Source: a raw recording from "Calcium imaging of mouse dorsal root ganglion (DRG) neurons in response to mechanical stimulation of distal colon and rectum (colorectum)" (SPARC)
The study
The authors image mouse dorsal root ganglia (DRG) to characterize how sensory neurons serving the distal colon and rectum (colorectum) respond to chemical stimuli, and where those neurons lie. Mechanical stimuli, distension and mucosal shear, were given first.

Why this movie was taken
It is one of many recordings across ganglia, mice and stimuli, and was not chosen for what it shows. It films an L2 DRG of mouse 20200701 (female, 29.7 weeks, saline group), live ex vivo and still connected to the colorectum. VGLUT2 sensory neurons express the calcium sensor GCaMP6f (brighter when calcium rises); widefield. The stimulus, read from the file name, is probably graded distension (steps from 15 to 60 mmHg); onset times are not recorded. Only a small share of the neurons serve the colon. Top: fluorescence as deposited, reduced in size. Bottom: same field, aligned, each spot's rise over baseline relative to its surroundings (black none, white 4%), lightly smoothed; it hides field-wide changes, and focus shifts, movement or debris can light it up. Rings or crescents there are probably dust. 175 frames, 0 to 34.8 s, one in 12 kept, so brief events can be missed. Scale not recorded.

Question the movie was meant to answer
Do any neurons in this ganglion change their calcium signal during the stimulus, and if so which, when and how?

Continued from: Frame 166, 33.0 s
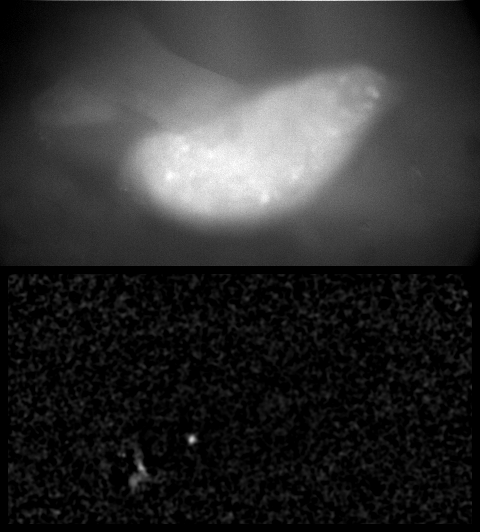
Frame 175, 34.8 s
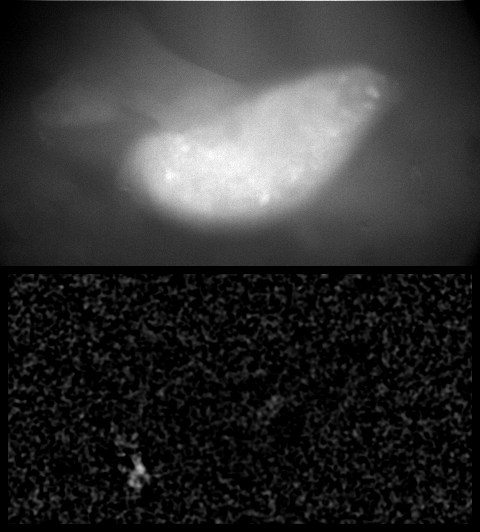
The blunt-half neuron has probably stopped firing and is clearing its calcium, completing one of the two largest transients in this recording. Its spot stays bright at 33.2 s, is clearly dimmer at 33.6 s, faint from 34.0 to 34.4 s, and lost in the noise by 34.8 s. Once spikes stop opening calcium channels, pumps and buffers should empty the soma in this graded way, here with a half-time of about 0.6 s, to which the sensor's own release of calcium contributes.

The tissue meanwhile holds a displaced position: the blunt-end strand and the interior patch on the concave side of the darkened area are both present from 33.2 s and still there at 34.8 s. The spot fades while they persist, so movement explains it poorly.

Overall, this neuron fires in repeated bursts from about 26 s, after isolated small transients at 1.4 and 18.6 s, while the interior and tapered-end neurons probably fire more weakly at other times. The cluster of late bursts could reflect a pressure step reaching its threshold, but spontaneous firing is equally possible without stimulus times.

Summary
Stretch of the gut wall can trigger spikes in colorectal afferent endings. Spikes that invade the soma in the ganglion open calcium channels, and GCaMP6f brightens until pumps and buffers clear the calcium. One neuron in the blunt half is the clearest responder. It gives small isolated transients at 1.4 and 18.6 s, then repeated bursts peaking near 26.2, 27.2, 29.4, 30.8, 32.4 and 33.0 s, up to about 5% above rest. Each rises within a few tenths of a second and halves in about 0.3 to 0.6 s.

Other neurons are weaker, at about 1.5 to 2%. One toward the tapered end is raised, unevenly, from about 9 to 15.4 s and again from about 23 to 26.6 s. An interior neuron rises from 21.2 to 22.8 s, a separate one farther toward the tapered end at 22.2 to 22.6 s, and one near mid-length at 9.2 to 10.2 s.

Throughout, the blunt-end margin probably rocked, moving several times farther than the ganglion's body. Flanking patches appear together with a diffuse convex-side patch (4.4, 28.4, 32.4 s), and the opposite marginal pattern with a patch on its concave side (23.6, 34.8 s).

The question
Yes in part. One blunt-half neuron changes its calcium signal in small, brief, repeated transients, mostly after 25.6 s, that do not follow the tissue movement. The interior neuron (21.2 to 22.8 s) very probably responds too; the tapered-end neuron probably does, and the outer and mid-length ones are likely but rest on single, faint rises. The signals at the blunt-end margin (28.4, 34.8 s) are better explained by movement. No large group is visibly recruited, although deep, weak or brief responses could be missed. Without onset times, I cannot say whether distension drove these neurons or whether they serve the colorectum. In another recording of this ganglion, also probably during distension, the interior and outer sites brightened again at 22.6 and about 24.4 to 25.8 s, but the margin shifted near those times and the blunt-half neuron stayed silent, so repeatability is unsettled.

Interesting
1. The blunt-half neuron's late bursts recur about every one to two seconds, the last two 0.6 s apart. In intact mouse ganglia a single spike usually adds more than 3%, and colorectal afferents near threshold give only a few spikes to a stimulus lasting seconds (PMC6513768), so each burst may be one or a few spikes. I am fairly sure of the firing and unsure of its cause. Synchronised pressure recording, repeated steps, full frame rate and retrograde labelling from the colorectum would test it.

2. The margin rocks irregularly, often reversing within about half a second. Gut tugging, perfusion flow or vibration could drive it. I am fairly sure it moves, but not why. Pausing perfusion, relaxing gut muscle with nifedipine while filming only movement (the drug also blocks neuronal calcium channels), or cutting the nerve last would separate these.

3. The tapered-end neuron holds a low, uneven rise for about six seconds, unlike the sharp transients of the blunt-half neuron. This could be sustained sparse firing, perhaps a slowly adapting afferent, or slower calcium clearance. I am moderately sure that it is active. Repeating the same pressure steps while recording spikes from that soma would decide.

